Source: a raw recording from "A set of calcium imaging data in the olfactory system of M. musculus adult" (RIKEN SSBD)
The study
In vivo two-photon GCaMP imaging of the adult mouse olfactory system (sensory neurons, their axon terminals in glomeruli, mitral/tufted cells), comparing activity during nasal airflow and during odors at several dilutions.

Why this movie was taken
One of many trials in the collection; narrow strips were scanned at about 28 Hz to follow single sniff cycles. The mouse is tracheotomized, with artificial sniffing (inferred, one cycle per 0.6 s). GCaMP3 reports calcium in mitral/tufted cells, inferred to be dendrites in glomeruli. Odor: valeraldehyde 1:100 (inferred from the label) for 12 s; onset is not recorded, inferred at about 55 s from other trials of the series. Both panels show the same 274 x 24 µm strip, 0.66 µm per pixel. Top: fluorescence (gray). Bottom: dF/F against the 48-53 s mean: black no change, red +30%, yellow +80%, white +150% or more, blue -25%, cyan -50%. Frames are 0.095 s apart, each a mean of 3 scans, covering 48.0-75.9 s of an 81 s recording. The dF/F is blurred (4 µm), without detector offset subtraction; motion and bleaching are uncorrected.

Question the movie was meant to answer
Does calcium signal in this strip change around the odor exposure, and if so where, when and in which direction?

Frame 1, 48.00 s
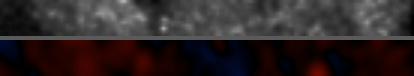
Mitral and tufted cells, the output neurons of the olfactory bulb, are at rest here, with GCaMP3 reporting calcium probably in their dendritic tufts. Each principal cell typically sends one apical tuft into a single glomerulus, where axons of sensory neurons sharing one odorant receptor release glutamate onto it. Periglomerular and short-axon cells inhibit these tufts and the sensory terminals, so an odor can raise calcium in one glomerulus and lower it in another. Known work also shows that nasal airflow alone can drive sensory neurons, partly through their mechanical sensitivity (PMC7378796), so artificial sniffing may already pace this circuit before valeraldehyde arrives.

The strip shows mottled neuropil in patches tens of micrometres wide, parted by dimmer gaps, as expected if it crosses several neighbouring glomeruli; the small bright spots beside one gap could be dendrite segments or a small cell, but a slice this narrow cannot settle that. Calcium sits close to the pre-odor mean: most tissue is within about 5% of it, a central patch is slightly below, and one small spot reaches only about +15%. With few photons per frame, these differences may be noise, and one frame cannot reveal sniff-locked rhythm. The test is whether odor moves whole glomeruli beyond this scatter, and in which direction.

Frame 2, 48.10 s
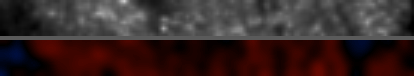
The mitral and tufted cell tufts are still at their pre-odor level, and no glomerulus has clearly responded. The central patch that was slightly below its mean is now slightly above it. Because that dip vanished within 0.1 s, it was probably flicker and not steady inhibition of one glomerulus. Most of the strip now sits weakly above baseline, well short of +30% in most places, while the resting pattern of neuropil and bright spots stays in place.

A small rise shared by neighbouring glomeruli is what airflow-driven input could produce, since many sensory neurons would be excited in the same sniff. This interval covers only about a sixth of the inferred 0.6 s cycle, though, and photon noise or slight tissue movement could do the same. Only a rise and fall repeating at the sniff period would favour airflow. The dim tissue at one end and a small spot near the other remain below baseline, but few photons make the dim end unreliable.

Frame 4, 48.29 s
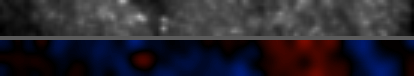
The mitral and tufted tufts no longer move together. Over 0.2 s calcium slips from slightly above to slightly below its pre-odor mean along much of the strip, while one patch about 50 µm wide, roughly the size of a small glomerulus or part of a larger one, stays about 5-15% above it. The bright far end beyond it dips the most, by some 5-10%.

Tufts in one glomerulus share sensory input, so they would be expected to rise and fall together, and other work finds sniff-locked calcium peaks spread over a range of phases in tufted and mitral cells (PMC7378796). This patch may therefore be peaking later than its neighbours, or it may follow the sniff less than they do; either weakens the earlier idea of a rise shared by all. Its persistence argues against pure photon noise, but opposite changes side by side could also come from slight tissue movement, as could the small bright spot rising at the edge of the dim gap. Repetition every 0.6 s is still needed.

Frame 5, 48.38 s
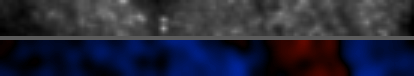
Calcium in most of the mitral and tufted tufts keeps falling, and the dip now covers nearly the whole strip except one glomerulus-sized patch. The tissue between the dim gap and that patch drops most, to about 10% below its mean and 15% at most, while the patch itself stays about 5% above its mean but is slightly weaker and narrower at its edges. Because the baseline is an average over several sniffs, a value below it need not mean inhibition; it may simply be the trough between two airflow-driven inputs, as GCaMP3 releases calcium and terminals fall quiet.

The decline has continued in the same direction across successive frames, which fits a slow rhythm better than photon noise. The patch that does not fall with its neighbours may have a later sniff phase or be more weakly paced. A small shift in focus could also dim much of the strip, though it would have to spare this patch. The rise in the small bright spot has already gone, so it was probably flicker or movement.

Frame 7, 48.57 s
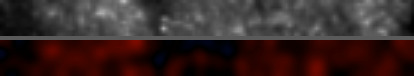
Calcium in the mitral and tufted tufts recovers from its trough within 0.2 s, as expected if a new airflow cycle makes sensory terminals release glutamate again. Most of the strip swings from below its mean to roughly 5-10% above it, a little more at its brightest points. Tufts between the dim end and the dim gap turn first. Those just beyond the gap stay low about 0.1 s longer and have only just passed baseline, so neighbouring glomeruli may follow the cycle at slightly different phases.

The return comes about 0.5 s after the earlier widespread rise, near the inferred 0.6 s sniff, but one cycle cannot establish a rhythm. The patch that stayed high through the trough is still above its mean, though no longer distinct; it could lag, clear its calcium more slowly, or follow the sniff only weakly. Breathing-locked movement remains possible, although the paired bright spots beside the gap vary no more than their usual frame-to-frame noise and so give no sign of it.

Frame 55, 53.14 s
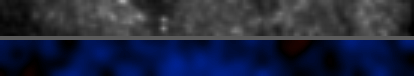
The mitral and tufted tufts are still in their pre-odor, rhythmic state, back in a trough about 5-10% below the mean. Calcium in the gap-side tissue, the region just beyond the gap and the bright far end has kept rising and falling by about 6% either side of its mean every 0.61 s since the earlier cycles, so the rhythm is now established and airflow-paced input is the best explanation. Averaged over these cycles the three regions peak within a few hundredths of a second of one another, with only a slight lag beyond the gap early on; the small lead of one or another in single cycles, here the far end by about 0.1 s, is not consistent.

The roughly 50 µm patch beside the far end differs. It is the one that stayed high in the first trough, and it carries only about a third of its neighbours' sniff modulation, drifting slowly by several percent and staying low here while the others peak. A late sniff phase is therefore less likely than weak airflow drive, perhaps because its receptor-defined sensory neurons respond little to air alone. The paired spots hold their place, arguing against sideways movement, although a breathing-locked focus shift remains possible. No sustained change has appeared beyond this rhythm.

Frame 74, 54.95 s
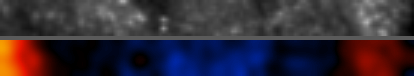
Valeraldehyde has probably reached the sensory neurons, because the tufts at the dim end make the first response that clearly exceeds the airflow rhythm. Calcium there edges above baseline at 54.86 s, then jumps within 0.1 s to about +60% at the border, fading over roughly 30 µm. Such a steep, local rise suggests synchronous glutamate release from terminals sharing a sensitive receptor, opening NMDA receptors and voltage-gated calcium channels in the tufts. The strip probably cuts only the edge of this glomerulus. Its resting fluorescence visibly brightens too, so my earlier doubt about the dim end does not apply to this change.

The bright far end also rises again to about +15%, only 0.3 s after its airflow peak, instead of entering a trough; this may be a weaker, second odor response. The region beyond the gap falls about 10% below its mean, no deeper than earlier troughs, so inhibition is not shown. The paired spots stay put, which argues against sideways movement.

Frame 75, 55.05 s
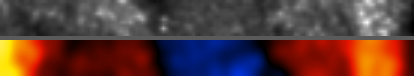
Valeraldehyde now drives a second glomerulus: calcium in the tufts at the bright far end climbs from about +15% to +50-60% within 0.1 s, well beyond the airflow rhythm, and their raw fluorescence brightens too. This confirms the tentative second response. It trails the dim end, now near +85%, by about 0.1 s, perhaps because its receptor is less sensitive to this odor and its sensory neurons recruit the tufts more slowly.

The 50 µm patch beside it jumps from slightly below its mean to about +15% in the same 0.1 s. That is faster than anything it did before odor, when airflow barely moved it, so it is probably the start of a third odor response. Tissue between the dim end and the gap reaches about +10%, which an airflow peak could still explain.

The roughly 65 µm region just beyond the gap stays about 10% low and up to 20% locally, its limits matching the resting anatomy. Inhibition by periglomerular or short-axon cells could hold it down, but so could a late trough; dips lasting through further sniffs would favour inhibition.

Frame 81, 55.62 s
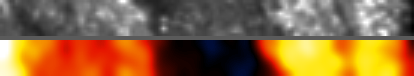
Valeraldehyde now drives tufts on both sides of the middle region. The 50 µm patch climbs from about +15% to +75-85% within 0.2 s, and the tissue between the dim end and the gap reaches roughly +55% over 0.3 s. Both rises far exceed the airflow peaks and brighten the raw neuropil, so the remaining doubt about the gap-side tissue is settled. The dim end keeps climbing, to about +140% at its edge by 55.62 s, the strongest response so far. At this 1:100 dose, the odor probably activates several receptor types, each at its own speed.

The bright far end peaks near +80% first, eases to about +55-60%, then climbs again by 55.62 s together with the patch, while the gap-side tissue is still declining. That suggests sniff-paced glutamate release riding on accumulated calcium, with different phases.

The middle region recovers to about +10%, then slips back to baseline. This brief return weakens the case for steady inhibition, though local inhibition or an insensitive receptor could explain its missing response. The sharp, fixed borders suggest that responses follow glomerular limits.

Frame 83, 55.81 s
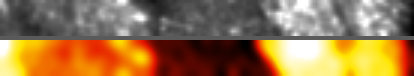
Valeraldehyde keeps driving the tufts, and their calcium builds with the new sniff. In the 50 µm patch it climbs from about +100% to about +140% at the core within 0.2 s, with the brightest part at the top of the +150% scale, making this the strongest response away from the dim end. The bright far end rises less, to about +90%. Renewed glutamate release probably adds calcium before the last load is cleared, and slow GCaMP3 kinetics would help the signal sum.

The tissue from the dim end to the gap stops declining and recovers to about +50%. One spot beside the gap reaches roughly +80% and brightens in the raw signal, so calcium is uneven there, perhaps because different dendrites are recruited.

The middle region stays near baseline, then rises to about +10% by 55.81 s. That is airflow-sized and further weakens steady inhibition. Its low level while the neighbours rise argues against light spilling from them.

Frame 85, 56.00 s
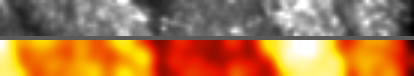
The middle region's tufts now join the response. Their calcium climbs from about +10% to +30% in 0.2 s, more than twice the airflow peaks of about 10%, and a bright spot within the region, perhaps a dendrite segment, brightens in the raw signal too. This is strong evidence against steady inhibition. More likely, valeraldehyde drives these tufts weakly and late, through a less sensitive receptor or after local inhibition eases.

The bright far end does the opposite, falling from about +90% to +55-60% as its sniff-driven glutamate input probably wanes and calcium is cleared. The 50 µm patch between them holds near +135-140% at its core, beginning to shrink only at the end. Calcium thus peaks first at the far end, then in the patch, with the middle region still rising, which supports different sniff phases. Light spilling from the patch should not grow while the patch holds steady, and a uniform focus shift fits these opposite changes poorly.

Tissue between the dim end and the gap stays near +50-60%.

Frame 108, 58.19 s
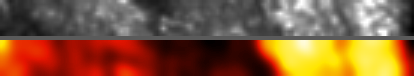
Valeraldehyde still drives the tufts, but the response is no longer uniform: it holds best at the bright far end and in the 50 µm patch and weakens elsewhere. Over the latest sniff cycle the far end swings between about +60% and +95%, at least as strong as at 56.00 s, and the patch between about +60% and +100%, its core below its first peak. Tissue between the dim end and the gap has come down from peaks near +60% to about +50%, sinking to +20-30% between sniffs, and the dim end has faded from about +115% to +50%. Sensory neuron adaptation or GABA-mediated inhibition of their terminals could cause this uneven decline; bleaching alone would not spare the far end.

The middle region's response did last for several sniffs. Its calcium kept climbing at each sniff, to about +35% near 56.6 and 57.2 s, roughly three times its airflow peaks, and now cycles between about +5% and +22%. It is therefore a weak, late glomerular response that is already fading, and not inhibition.

The patch now peaks and troughs within about 0.1 s of the far end, while the gap-side tissue follows the far end by about 0.2 s, although the two were in step before odor. Stronger receptor current probably brings some sensory neurons to threshold earlier in the sniff, so odor and air recruit different glomeruli at different phases.

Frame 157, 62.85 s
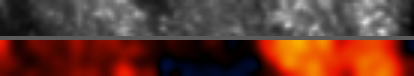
The tufts now divide into two groups: one keeps following valeraldehyde, while the other drifts back toward its airflow rhythm. Over the latest sniff, calcium in the 50 µm patch swings between about +50% and +80%, and in the bright far end between about +40% and +75%, only modestly below the 58 s cycle. The dim end, the first to respond, falls from about +50% to +10-20% at its edge, and gap-side tissue now cycles from about +5% to +25%.

Sensory adaptation or presynaptic GABA inhibition could cause this uneven loss. It does not simply follow the order of recruitment, because the dim end and the far end started 0.1 s apart and only the dim end has faded; each receptor type or glomerulus probably adapts at its own rate. Bleaching may add a little, but does not explain the selectivity.

Sniff timing persists: the far end peaks first, the patch within 0.1 s, and gap-side tissue about 0.2 s after the far end, rising while they fall, which a uniform focus shift would not produce. Presynaptic GABA-B inhibition is an unlikely source of this timing, since in other work it changed the gain of sensory input but hardly its inhalation-linked timing (PMC8578712). The middle region swings only between baseline and about +10-15%, back to its pre-odor size, so no inhibition is evident.

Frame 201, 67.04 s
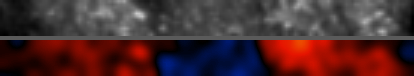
Valeraldehyde still drives the 50 µm patch and the bright far end at each sniff, but their tufts carry less calcium between sniffs. The last full cycle took the patch from about +30% to +55% and the far end from about +20% to +55%, climbing within 0.3 s and falling over about 0.3 s. Sensory adaptation or presynaptic GABA inhibition has probably reduced the accumulated load while fresh glutamate release persists. The odor should be ending about now, but the present decline, only slightly below the previous trough, still looks like an ordinary one, so offset is not shown.

The gap-side tissue cycles from near baseline to about +20%, still peaking 0.1-0.2 s after the patch, and the dim end has settled at about +5-15%, so bleaching alone cannot explain the selective loss.

The middle region has slid from about +10% peaks to between +5% and 5% below its mean. Its swing is close to the pre-odor size and its level only slightly lower, so its weak odor response has run down; lateral inhibition is not needed to explain this.

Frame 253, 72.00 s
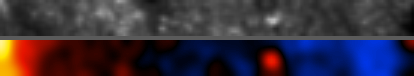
Valeraldehyde has gone, and the tufts reverse their pattern. The 50 µm patch and bright far end miss their next sniff peak and fall through baseline between about 67.0 and 67.5 s, the expected 12 s after onset. They then stay flat, about 10-15% and 20% below the pre-odor mean, and the far end's airflow rhythm shrinks from 6-7% to under 1%. The dim end, which had faded while odor was still present, does the opposite: from 67.4 s its calcium climbs over about 2.5 s until its edge swings between about +55% and +100% at each sniff, in step with the gap-side tufts, which cycle from about +5% to +25%.

These changes are probably neural. Landmarks shift sideways by at most about 1 µm, far too little to brighten the dim end this much; the brightening has the same spatial outline as its odor response, and three other trials of this field repeat it together with the far-end loss. Inverted glomerular responses after odor are known in mouse mitral and tufted dendrites (PMC13066794). The patch and far end may have lost airflow drive through adapted sensory neurons, or be held down by lasting inhibition. The dim end may be released from inhibition, or its sensory neurons may recover from overdrive, since sustained depolarization can silence them, as shown mainly in neurons lacking olfactory marker protein (PMC7198493).

The middle region sits about 8% low and now peaks some 0.24 s before the gap-side tufts, almost opposite to them, although the two were in step before odor. A bright spot at the patch's border lights up near 70.0 s and holds for about 2 s; absent from the other trials, it is probably one cell's calcium event, although a local focus change is possible.

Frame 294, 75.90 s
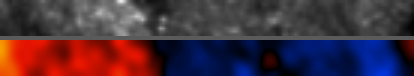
The after-response is starting to relax. At the dim end's edge, calcium swings have come down from about +65-100% to +35-60%, still paced by airflow. The bright far end is recovering from about 20% to 10-15% below its mean, with a hint of rhythm returning, and the patch from about 10% to 7% low. Landmarks stay where they were at 72.00 s, so slow neural recovery, as adapted sensory neurons regain sensitivity or inhibition wanes, fits better than tissue drifting back into place. Bleaching would not reverse.

The gap-side tufts follow airflow throughout: calcium falls from about +20% to baseline over 0.3 s, then returns to about +25% within another 0.3 s. These peaks exceed the pre-odor 5-10%, so raised excitability, released inhibition or lingering odor may be adding to the airflow input. The middle region still rises first, from about 10-15% below its mean to baseline, and is falling again as the gap-side tufts peak. A uniform focus shift would not produce such opposite movements.

The bright spot at the patch's border has largely faded, as a single cell's calcium event would. The strip thus shows clear, uneven odor excitation, followed by suppression in the glomeruli that were driven to the end and rebound in the one that had faded. Whether that suppression is inhibition or lost sensory input cannot be told from the tufts alone.

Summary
The tufts of mitral and tufted cells collect glutamate from odor-sensitive axons in glomeruli, and GCaMP3 reports the resulting calcium. From 48 to about 54.8 s, calcium in the gap-side tissue, middle region and bright far end swings about 5-10% either side of its mean every 0.61 s, nearly in step, consistent with airflow-paced input; the 50 µm patch follows only weakly. Valeraldehyde then recruits the glomeruli in turn: the dim end by 54.95 s, the far end by 55.05 s, the patch and gap-side tissue by about 55.1 s, and the middle region last, near 55.9 s. Calcium builds over the next sniffs, to about +140% at the dim end and at the patch's core, while the middle region reaches only about +35%. Sensory adaptation or presynaptic inhibition probably then shrinks the response unevenly, almost fully at the dim end but only gradually in the patch and far end. The patch's border shows sniff-paced peaks throughout the odor and a collapse over about half a second around 67.3 s. Afterwards the pattern inverts: the patch and far end sit below baseline without rhythm, the dim end rebounds to as much as about +100%, and the gap-side tufts keep cycling.

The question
Yes. Calcium rises with the inferred odor period from about 54.95 s, far beyond the airflow rhythm, and the raw fluorescence brightens with it (55.62 and 58.19 s). Excitation is the direction in every glomerulus while odor is present, including the weak, late middle region; none shows sustained inhibition. The fall through baseline between 67.0 and 67.5 s, about 12 s after onset, matches the stated odor duration. Decreases appear only after odor: about 20% in the far end, 10-15% in the patch and 8% in the middle region, while the dim end rises again (72.00 s). These after-effects repeat in three other trials of the same field, landmarks move by no more than about 1 µm, and the far end begins to recover by 75.90 s, so focus drift and bleaching are unlikely to explain them. Their cause, lost sensory drive or inhibition, is not shown, and odor onset was not recorded.

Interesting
1. Sniff phase depends on the stimulus. Before odor the far end and gap-side tissue peak together; during odor the far end leads by about 0.2 s, with the patch close behind it; after odor the middle region leads the gap-side tissue by about 0.24 s, nearly opposite to it. All three patterns repeat across four trials, so confidence is fairly high for the shifts and low for their cause. Presynaptic GABA-B inhibition is a poor candidate, as it changes gain more than timing (PMC8578712); measure phase across dilutions, in sensory terminals and tufts.

2. Glomeruli fade at different rates: the dim end and gap side lose most of their response by 62.85 s, while the patch and far end still respond at each sniff. In this trial the fading does not follow the order of onset. Receptor adaptation or presynaptic GABA inhibition could differ between them. Confidence is high for the difference, low for the cause; image terminals and tufts together, with and without GABA-B block.

3. The after-image is inverted: glomeruli driven to the end of the odor fall silent, and the one that faded early rebounds with each sniff (72.00 s). Inverted responses after odor are known in mouse glomeruli (PMC13066794), and here they appear at the resolution of single sniffs. Recovery of overdriven sensory neurons as the odor clears, or release from lateral inhibition, could explain the rebound. Confidence is high that it happens, low for the mechanism; terminal imaging and lower dilutions would separate the two, since weaker odor should not overdrive the sensory neurons.

